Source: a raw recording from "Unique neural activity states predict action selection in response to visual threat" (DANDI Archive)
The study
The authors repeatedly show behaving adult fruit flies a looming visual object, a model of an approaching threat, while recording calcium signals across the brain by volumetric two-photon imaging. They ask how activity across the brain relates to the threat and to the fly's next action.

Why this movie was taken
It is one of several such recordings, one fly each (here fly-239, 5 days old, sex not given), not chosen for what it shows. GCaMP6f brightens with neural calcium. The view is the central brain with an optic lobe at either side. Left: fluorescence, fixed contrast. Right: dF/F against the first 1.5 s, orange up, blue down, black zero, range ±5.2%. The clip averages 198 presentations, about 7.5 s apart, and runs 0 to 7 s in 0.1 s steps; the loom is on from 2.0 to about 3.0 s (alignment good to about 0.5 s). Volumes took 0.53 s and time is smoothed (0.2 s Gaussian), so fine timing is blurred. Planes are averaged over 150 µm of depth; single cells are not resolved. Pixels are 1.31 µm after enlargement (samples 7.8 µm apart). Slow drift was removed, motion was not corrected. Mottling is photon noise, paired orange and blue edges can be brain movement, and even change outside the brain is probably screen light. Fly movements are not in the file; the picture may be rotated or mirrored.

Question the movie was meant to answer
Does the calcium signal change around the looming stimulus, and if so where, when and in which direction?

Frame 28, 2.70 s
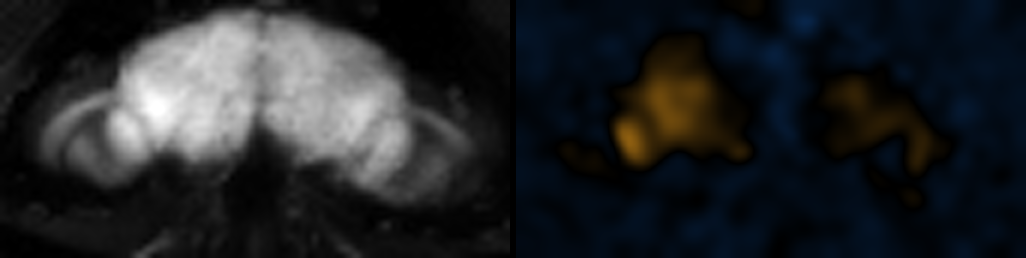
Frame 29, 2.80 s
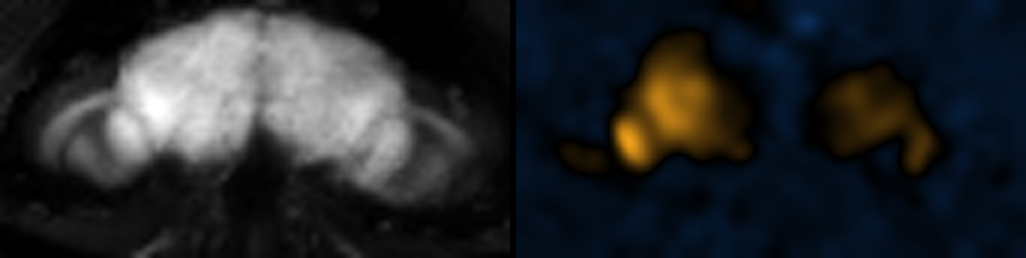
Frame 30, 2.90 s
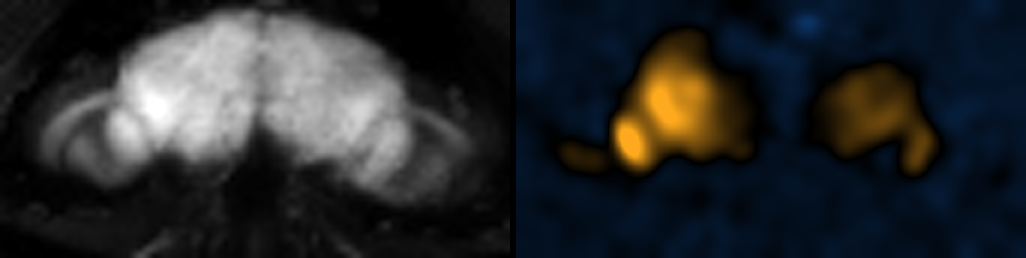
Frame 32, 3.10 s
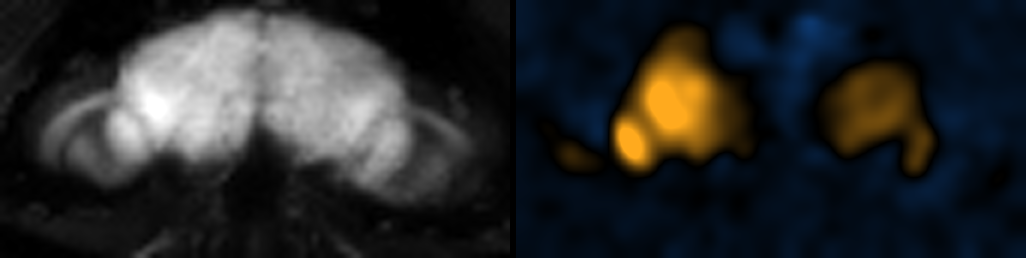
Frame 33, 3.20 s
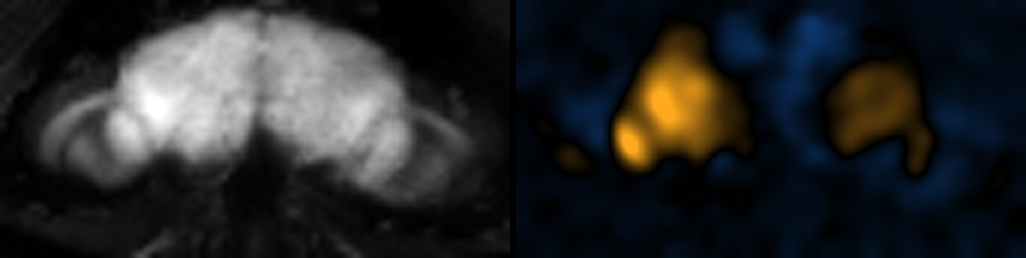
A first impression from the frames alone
The weaker side differs in kind: its response is mainly central and outlasts its own lateral lobe, so it may be driven across the midline. Frames: on the stronger side the probable lobula complex leads the adjoining central brain (about +10% against +6 to 7% at the peak, from the notes). On the weaker side the central patch is at least as prominent as the lateral lobe. After 3.0 s the weaker lateral lobe fades first and is nearly gone by 3.4 s, while its central patch is still clear. The stronger side also has an upward-pointing central extension that the weaker side lacks. Inference: simply scaling down one eye's drive would keep the lobe-to-centre ratio, so part of the weaker side's central activity may arrive from the other hemisphere through commissural or bilateral neurons. A decrease added more strongly over the weaker lateral lobe could also produce this.

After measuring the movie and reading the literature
Weaker brain side fades early, cause not shown
When a fly sees an approaching object, the less active side of its brain shows much the same pattern as the active side, only smaller; in two of five flies its outer part fades unusually early, which a broad later drop in signal explains only partly, and nothing here shows signals crossing between the two sides.

First, what cannot be tested: crossing between hemispheres needs one eye covered, one side silenced, or a loom of known side. None is in these movies.

The claim was that the less active hemisphere responds differently in kind: mainly centrally, outlasting its own lateral lobe. The 'mainly central' part fails. Recomputed from fluorescence, the weak lobe peaks at 3.0% and its centre at 2.2%; the strong side at 8.5% and 5.4%. The weak/strong ratio of ratios is 0.84 with a region-placement range of 0.65-1.15. The displayed panel reads 0.95 on the weak side, but recomputation gives 1.29 without and 1.39 with stray-light correction, so smoothing and damping of a small dim lobe, not stray light, probably made the impression. Across 5 flies the weaker side is clearly more central in 1, and that is not this fly.

The early fade is seen. At 3.4 s the weak lobe keeps 5% of its peak and its centre 35%. It occurs in 2 of 5 flies. A broad decrease, reaching -1.8% in tissue beside the lobe, is present. Fitted outside the fade, it lowers the error in predicting the weak lobe from 0.78 to 0.33-0.39, around the best 5% of placebo patches. Against this reading, the same correction worsens the prediction of the weak centre (0.13 to 0.19-0.22), and leaves a lobe-centre gap of 0.19-0.25 against 0.27 before and 0.08 on the strong side. In the second fly with the fade the gap also persists (0.24-0.30). So the decrease is a partial explanation, and I lowered its probability.

The dorsal extension is missing on the weak side in this fly, but in 1 of 5 only, and reversed in 2.

Averaging could contribute: 198 presentations with different movements are pooled, 150 um of depth is collapsed, and planes within a 0.53 s volume are sampled at different times, enough to create a 0.1 s lag. A shift of the whole brain is at most about 0.2 px.

The central patch lies where lobula output ends on its own side (established knowledge; identity inferred), so direct drive suffices. Crossed loom signals are already known: the giant fibre responds to the opposite eye (PMC10263144), while a documented link between LC6 glomeruli is putatively inhibitory (PMC7744102). The weak centre does follow the strong centre closely, but shared stimulus drive predicts that too. The source paper was not found; its record does not mention hemispheres. What stays is a descriptive early fade in 2 of 5 flies, cause untested, and of low interest.

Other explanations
1. Visible crossed drive. For: the weak centre follows the strong centre closely by scaling alone (held-out error 0.13), better than its own lobe (R2 0.917 against 0.874), and the gap is not closed by the decrease. Against: strong lobe and centre have nearly one time course (R2 0.985), so shared stimulus drive predicts the same; the ratio change is clear in only 1 of 5 flies, a different fly from the two with the fade. About 10%.
2. Display smoothing and damping of the small dim lobe: accounts for 'centre at least as prominent' (panel 0.95, recomputed 1.29-1.39). Does not explain the fade.
3. Slice timing: planes in a 0.53 s volume are sampled at different times; depth or tilt could give all of the 0.1 s lag. Cannot be tested after depth averaging.
4. Retinal position: each eye sees a different part of the loom and recruits different projection neurons, giving another dorsal extent and decay without crossing. Plausible, about 20%; loom side is not recorded.
5. Movement: lateral shift too small to matter; axial motion of the dim lobe edge not excluded.

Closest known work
Nearest: PMC10263144 (opened in passages). The giant fibre, with dendrites on one side, responds to looms at the opposite eye; painting that eye removes most of that response, implying an unidentified commissural pathway. Same: crossed loom information. Differs: single-neuron recordings with controlled side and eye occlusion.
PMC7744102 (opened in passages). LC6G1 neurons link the two LC6 glomeruli and are putatively inhibitory; simultaneous opposite-side looms reduce LC6G2 responses. Same: a crossed link in this kind of target. Differs: suppression, not excitatory spill-over.
PMC5293491 (abstract only): lobula columnar cells project to optic glomeruli, some types loom-responsive.
Left as new after these: only the descriptive early fade of the weaker lobe in 2 of 5 flies, with no cause shown.

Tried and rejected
Tests the claim needs but that cannot be run: covering one eye, silencing one side's projection neurons, looms of known side, single trials, depth-resolved timing.

Raw right-panel ratios rejected (smoothing, damping, near-clipping). Stray light as the main cause of the ratio: rejected on check. Opposite centre as a regressor for crossing: rejected, nearly collinear. Full-weight decrease subtraction over-corrects (lobe half-fall 3.6 s). Full-window fits gave R2 0.973 against 0.836 and a right/left scale of 0.36-0.39 (lobe) against 0.40-0.43 (centre); I now rely on the held-out version, which is less favourable. Positive control: an extra strong-centre copy in the weak centre lowers lobe/centre to 1.11 or 0.93. 1.11 lies just outside and 0.93 clearly outside the jitter range of 1.15-1.63, so a large spill-over would show and a small one would not. Local shift estimates in responding lobes not used.

